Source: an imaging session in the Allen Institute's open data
# Strong, fast gratings quieten most inhibitory neurons in upper visual cortex

Halfway through this session, a long series of high-contrast moving stripes ended and the screen stayed grey. The mouse kept running. Within seconds, most of the inhibitory neurons in its primary visual cortex became more active: 364 of 442 cells rose, and the population's mean calcium signal went from 13% to 44% above baseline. A small group went the other way and fell almost silent.

Inhibition is often pictured as growing in step with sensory drive. In this piece of cortex, only about one inhibitory cell in eight was lastingly recruited by rising contrast. Most were turned down, with contrast acting most strongly near the surface and speed deeper down. Later the mouse sat almost motionless for 26 minutes, and its inhibitory cells began to alternate in slow swells that its behaviour barely betrayed.

## The circuit and the experiment

Cortical inhibitory neurons fall into a few families. Parvalbumin (PV) cells inhibit the cell bodies of excitatory neurons, and somatostatin (SST) cells their dendrites. Vasoactive intestinal peptide (VIP) cells mainly inhibit SST cells, which inhibit them in return. Neurogliaform cells, common in layer 1, provide slow, diffuse inhibition. Because these families inhibit one another, a stimulus that drives one can silence the rest.

In this female mouse, four and a half months old, the calcium indicator jGCaMP8s was targeted to all inhibitory families together. Eight planes, 400 µm wide and 40 to 310 µm deep, were imaged about 11 times a second for 63 minutes. They span layer 1 and layer 2/3. The 442 cell bodies exclude those at the image edge and those apparently seen twice in different planes. No cell's family is known, so every family assignment below is a guess.

The mouse belonged to a learning study but had no task in this session. It was free to run on a disc while it watched 1,094 drifting gratings, each lasting 2 seconds, in eight directions, with 1 second of grey between them. Some blocks varied contrast from 5% to 80% at a drift rate of 1 Hz. Others varied drift rate from 1 to 15 Hz at 80% contrast. Both kinds were shown in each half of the session, with six minutes of grey between the halves, and 26 trials were left blank. The stored stimulus times were 20 seconds early, as the session log and the cells' responses both show. Trials carried only a code, so their contrasts and rates are inferred from the responses; the order of the three fastest rates and the absolute directions are assumed.

Activity is given as ΔF/F, the fractional rise in fluorescence over a cell's slow baseline. Unless stated otherwise, a response is the change from just before a grating to its final second.

## Most cells lose activity as the stimulus strengthens

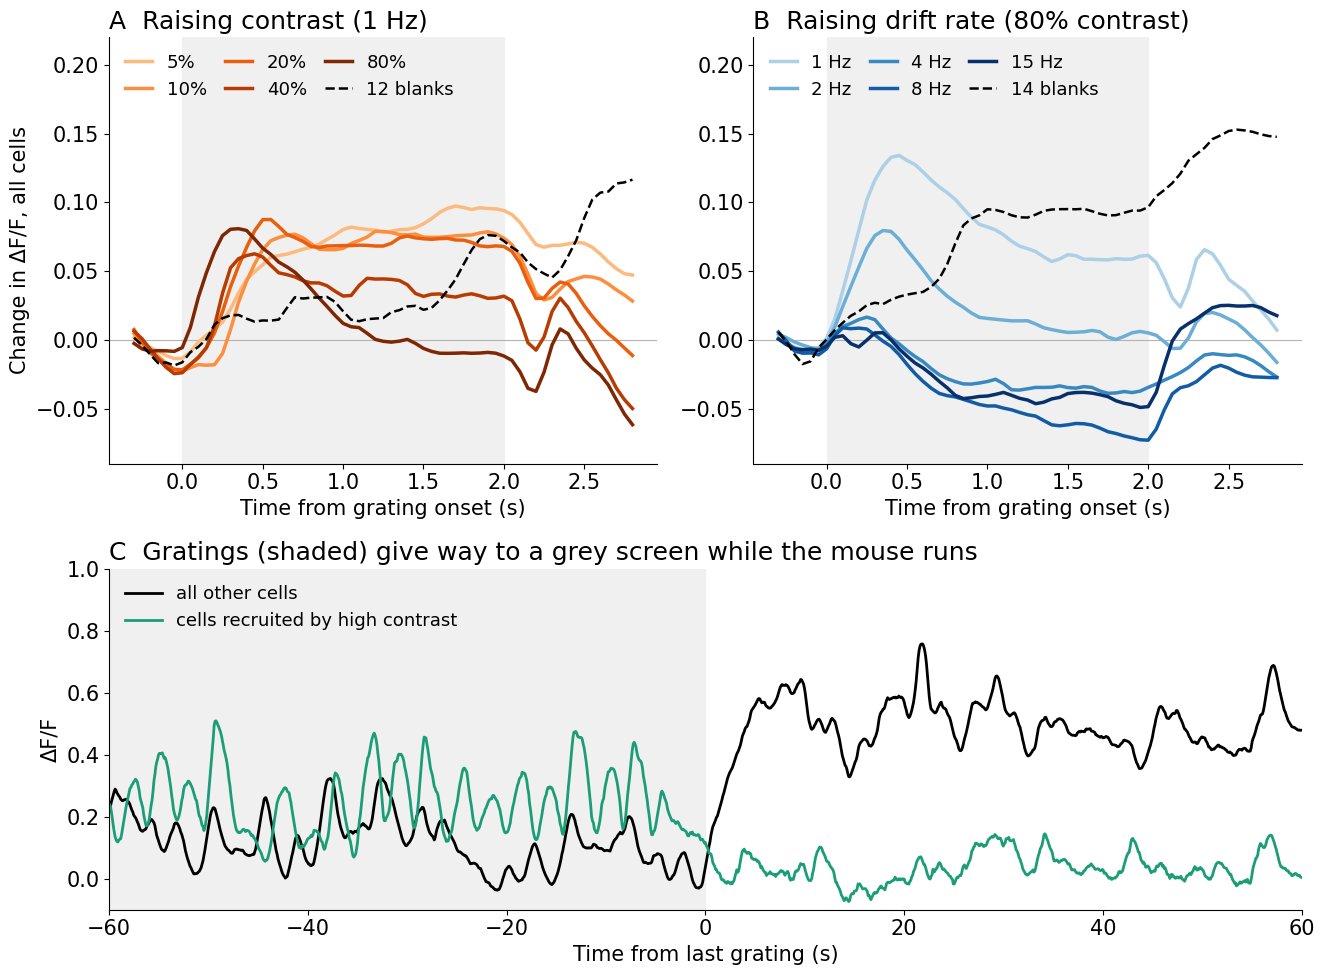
High contrast first excited the population and then withdrew that excitation (panel A). At 80% contrast, mean activity peaked after about 0.35 seconds, and by 0.6 seconds it had dropped below the response to 5% contrast. In the final second, 257 cells (58%) responded significantly less to 80% than to 5% contrast, and only 52 (12%) responded more.

Speed had a larger effect, and it all but abolished the opening burst (panel B). The mean response went from +0.06 at 1 Hz to −0.06 at 8 Hz. Between those rates 299 cells (68%) lost activity and 24 gained. Fast gratings were not simply invisible to these cells: at 8 Hz, 211 cells were significantly less active than on blank trials, against 45 that were more active.

The suppression appeared in both running and still trials, and stronger gratings did not make the mouse slow down. Nor was it stray light from the surrounding mesh of fibres, the neuropil. With that signal subtracted in full, 228 cells still declined with contrast and 268 with speed.

Activity also climbed on the few blank trials, by 0.09 in the speed blocks and an uncertain 0.04 in the contrast blocks. Part of the 0.09 response to 5% gratings may therefore be recovery from the previous trial, but probably not all, since it was still 0.08 after another faint grating. Baselines also drifted with context. The identical 80%, 1 Hz grating seemed more effective among fast gratings than among faint ones, yet the population reached about the same level in both (0.21 and 0.20). It had merely started lower.

The release at the start of the grey screen (panel C) was probably this recovery running its course. It happened only once, and arousal may have enlarged it: when the mouse resumed running at the session's end, activity reached 0.38 despite the same strong gratings. In the still mouse, mean activity was 0.14 among those gratings, 0.24 on grey and 0.26 in the milder contrast series that followed.

The early burst and later decline suggest that fast excitation arrives first and is then overtaken, either by inhibition from other interneurons or by a fall in local excitatory firing. Excitatory cells were not recorded, so both remain possible.

## Contrast acts most near the surface, speed deeper down

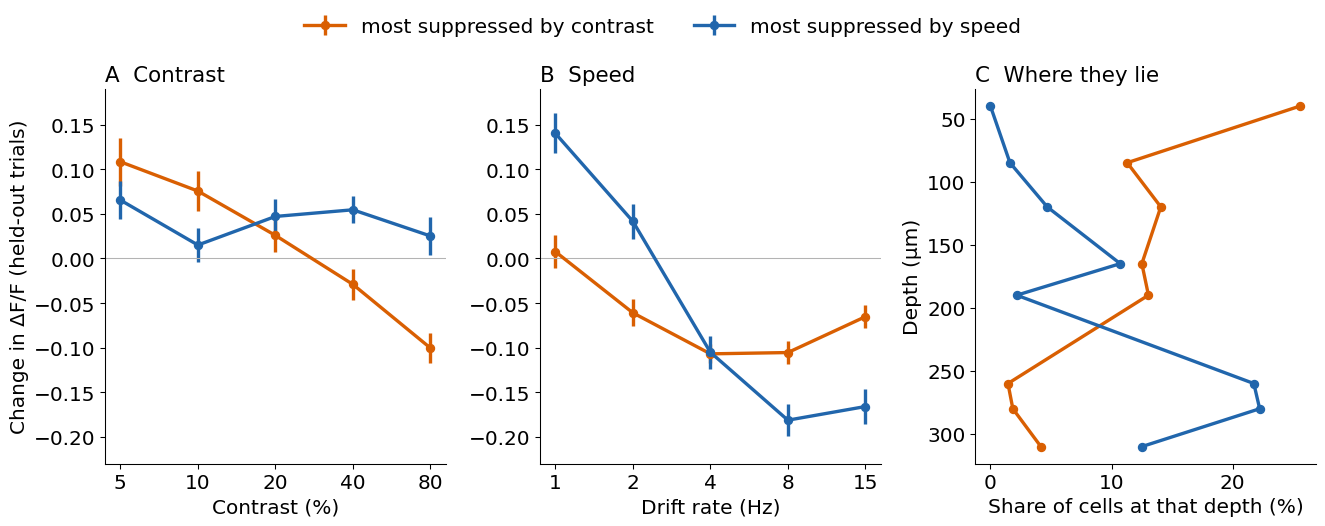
The two kinds of suppression were independent. Each was a repeatable property of a cell, correlating at about 0.7 between the session's halves, but one did not predict the other (correlation −0.04). About 40% of cells showed both, as chance would predict, and both occurred at every depth.

The extremes, however, lay at different depths. Of the 44 cells (a tenth) most suppressed by contrast in the first half, 40 were within 190 µm of the surface, and they made up a quarter of the cells at 40 µm. Of the 44 most suppressed by speed, 33 lay at 260 to 310 µm, in planes that held only 39% of all cells. The split was similar in the second half, during running, during stillness and after full neuropil subtraction. Across all cells the gradient was gentle, each effect correlating with depth at only about 0.2.

On the later trials, which played no part in choosing them, the superficial group declined steadily from +0.11 at 5% contrast to −0.10 at 80%. The deep group hardly distinguished those contrasts (+0.07 and +0.03), but swung from +0.14 at 1 Hz to −0.18 at 8 Hz. The superficial cells also declined with speed, and high contrast may have left them little room to fall further.

Other work shows that VIP cells prefer low contrast and are suppressed by high contrast (Millman and colleagues, eLife, 2020). A 2024 preprint reports a similar preference in layer 1 neurogliaform cells (PMC11247929). Either could supply the superficial group.

The deep group is more puzzling. Its cell bodies were large (median diameter 15.3 µm), but so were deep cells generally (15.0 µm), among which larger cells were only slightly more suppressed. Size and depth would fit PV basket cells that follow a local excitatory network tuned to slow motion. In another study, identified PV cells were almost exclusively excited by gratings, and the consistently suppressed family was the one marked by the gene Sncg (Bugeon and colleagues, Nature, 2022). Those gratings drifted at 2 Hz for half a second, however, so they may have caught only the opening burst.

## A driven minority gains strength during running

The 52 cells recruited by high contrast occurred at every depth. Their response built up for about 0.7 seconds and persisted while the majority declined. On the grey screen they were nearly silent, whether the mouse ran or not (0.02 and 0.01). Running instead amplified their visual response. To gratings of 1 to 4 Hz they responded with 0.29 during running and 0.12 during stillness, and a similar gain appeared in both halves of the session.

In the first contrast block, going from 5% to 80% added 0.15 to the driven cells in the still mouse and 0.31 in the running mouse. The same step took 0.11 from the suppressed cells during stillness and 0.32 during running, but only because they had further to fall. Running doubled their activity at 5% contrast (0.44 against 0.22), and 80% contrast brought them to about 0.12 in either state. High contrast thus cancelled the boost that running gave them.

SST cells are known to prefer high contrast, and locomotion increases their responses to large stimuli (Dipoppa and colleagues, Neuron, 2018). They also inhibit other interneurons, which makes them the obvious candidate for the source of suppression.

Trial-by-trial variation gives that idea little support. Across repeats of the same strong grating, the two populations fluctuated together, with a correlation of +0.62 during stillness and +0.14 during running. Full neuropil subtraction lowered these to about +0.4 and −0.2, so the sign during running is uncertain. In the quiet animal, shared input probably outweighs any direct opposition.

The fastest gratings had their own minority. Forty-six cells were excited by 15 Hz and preferred it to 1 Hz in the first half, and 38 kept that order in the second. Only eight belonged to the contrast-driven group.

## Rest has its own inhibitory cells

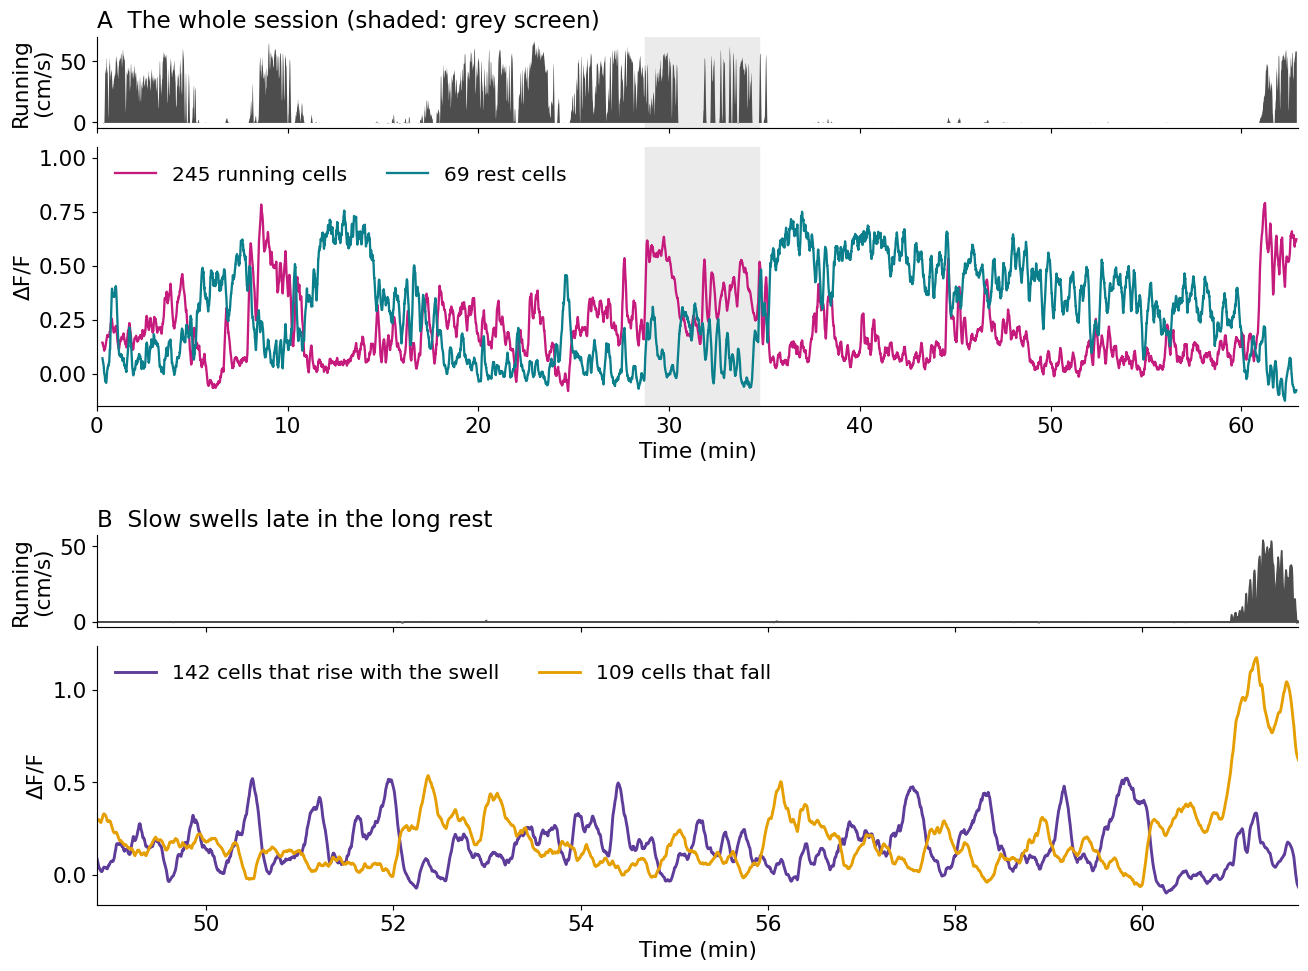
The mouse ran for a third of the session, mostly in the first half, typically at 43 cm/s. Running raised the activity of 245 cells (55%), from a median of 0.07 to 0.25. Another 69 cells (16%) did the reverse, and by a wide margin: 0.36 during stillness against 0.05 during running. Chance alignment of slow fluctuations would yield about 22 cells in the two groups combined.

These rest cells were commonest near the surface. They formed 26% of cells at 40 to 85 µm and 9% at 260 to 310 µm. Running cells formed only 26% of the shallowest plane but about 61% from 120 µm down. Each cell's relation to running was much the same in the first and last blocks (correlation 0.79 across cells) and largely carried over to the grey screen (0.67).

Rest cells took over slowly. In the contrast blocks they averaged 0.14 during running, 0.33 at 3 to 10 seconds after a stop, 0.45 at 10 to 30 seconds, and 0.54 thereafter. A simple displacement of the brain during running should reverse much faster. Their raw fluorescence also dimmed by 6 to 8% during running while the surrounding neuropil brightened slightly, so background correction did not create the effect.

A handover lasting tens of seconds suggests that these cells follow arousal more than the legs. They were no pure gauge of it: they reached only 0.24 in rests on the grey screen, and faded from about 0.6 to 0.3 over the longest rest, partly as the stimulus block changed. Bugeon and colleagues found that interneuron subtypes active at rest express more inhibitory acetylcholine receptors. They included PV basket cells, but also some neurogliaform cells and a putative layer 1 type of VIP cell, which would fit the shallow location here. Release from acetylcholine is a plausible mechanism, though it was not measured.

## Stillness is not one state

From about minute 35 to minute 61 the mouse hardly moved. Late in this rest, large slow swells spread through the population (panel B above). Over the eleven minutes when they were clearest, a single pattern accounted for 40% of the trial-to-trial variation that the gratings left unexplained. It was followed closely by 142 cells (correlation above 0.5), whose mean activity rose from 0.04 in the troughs to 0.34 at the crests. Another 109 cells moved the opposite way (correlation below −0.3).

The cells kept their roles between the earlier and later parts of this period (correlation 0.94). The same cells fluctuated about half as much during two short rests early in the session, though those fell in a different kind of stimulus block. The recent sequence of gratings did not predict the swells.

Troughs looked like brief arousals. Tiny movements of the disc clustered in them, and 77 of the 109 cells active in troughs were running cells. The swell was not just the rest cells waxing and waning, however, since only 25 of its 142 followers were rest cells. The last swell collapsed about 50 seconds before the mouse began to run again, although earlier collapses led to no running.

The swells did not shut out vision. Grating direction could be read from the population on about 80% of crest trials, about as often as in the troughs or more, which argues against closed eyes at the crests.

The ten largest crests mostly came 40 to 50 seconds apart, with two gaps of over two minutes. Noradrenaline release in sleeping mice cycles every 30 to 50 seconds (eLife, 2026, PMC13524380), and one guess is that a drowsy animal's arousal system was pacing these cells. The swells were no more rhythmic than slow random fluctuation would be, though. Without pupil or brain-wave recordings, drowsiness remains an interpretation.

## Direction signals are weak in single cells but lasting

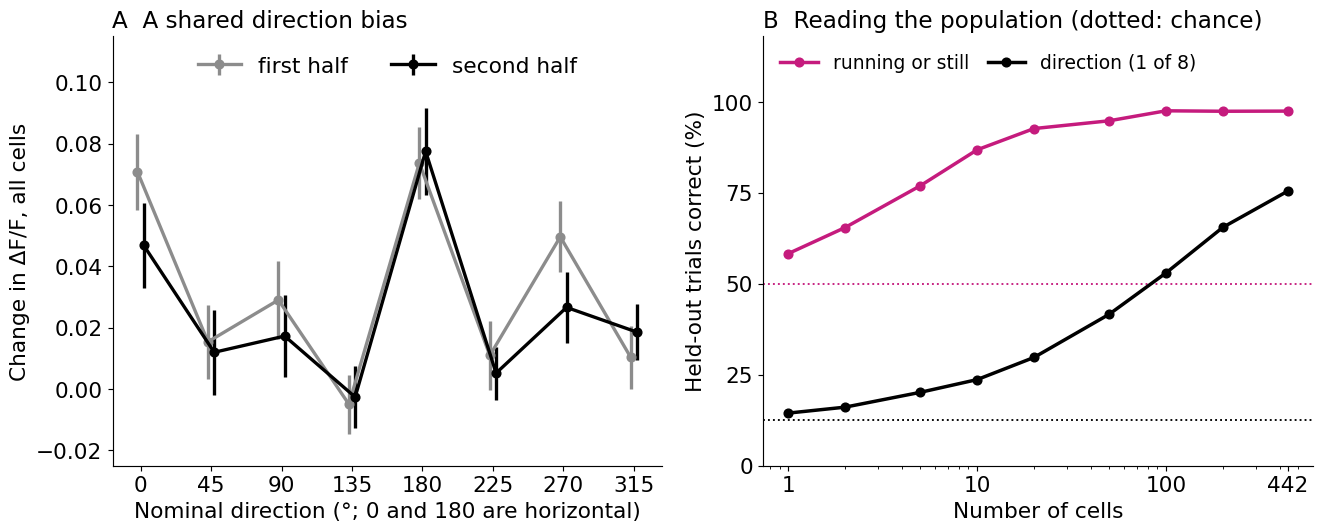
Direction of motion measurably affected 414 cells, yet it explained only 3% of response variance in the typical cell. Much of the tuning was shared. Taken over the whole grating, responses were largest for one of the two presumably horizontal directions in 68% of cells, where an even spread would give 25%. The bias was weaker at 8 to 15 Hz (38%). It held in both halves, but the balance between its two directions did not: they were level at first, and one led later. The neuropil had the same bias. It may be inherited from common input, and unmeasured eye movements could contribute.

Cells also had lasting preferences of their own. A typical cell's direction tuning correlated at 0.69 between halves, compared with 0.80 between interleaved trials and 0.31 between different cells. With the shared population signal removed, the match between halves was still 0.61, against 0.02 between different cells. The single best direction was more fragile. It repeated in 43% of cells between halves and 47% between interleaved trials, so most apparent switching was noise.

This stability survived a change from mostly running to mostly resting and a focal drift of 5 to 11 µm. It is what would be expected if each interneuron pools many excitatory inputs with a small, fixed imbalance among them.

## A few cells report running, but direction needs hundreds

Ten randomly chosen cells told running from stillness on 87% of held-out trials, and twenty reached 93%. Direction, one of eight, was read correctly on 24% of trials from ten cells, 53% from a hundred and 76% from all 442, with accuracy still climbing. Chance was 12.5%, and the neuropil alone gave about 50%. Nearly three quarters of the cells' errors named the opposite direction, so the population carried the stripes' orientation better than their heading. A readout learned on one half of the session scored about 65% on the other, against 71% within a half.

Low mean activity did not mean little information. Direction was read on 73% of trials at 8 Hz, where suppression was deepest, and on 54% even at 5% contrast. The likely reason for the difference in cell numbers is that state moves individual cells a long way, whereas direction is spread over many small biases.

Almost no cell stood apart from the stimuli. Only five of the 442 showed no dependence on direction, contrast or speed, and all five were among the dimmest 5% of cells, so poor signal is the simplest explanation. Even after discounting everything a cell shared with its surrounding neuropil, 380 cells (86%) remained stimulus dependent. Truly silent cells could have escaped detection, but those seen here were nearly all engaged by vision, many of them through a fall in activity.

## What one session can say

These are calcium signals from one column in one mouse, with gratings that presumably filled the screen; small patches might act differently. The signals do not measure the inhibition that excitatory cells receive, and a small driven minority could outweigh a quietened majority. What the session does show is that the identity of the active inhibitory cells changes with contrast, speed and state, and changes differently at different depths. Molecular identification of the deep, speed-suppressed cells would be the most informative next step.

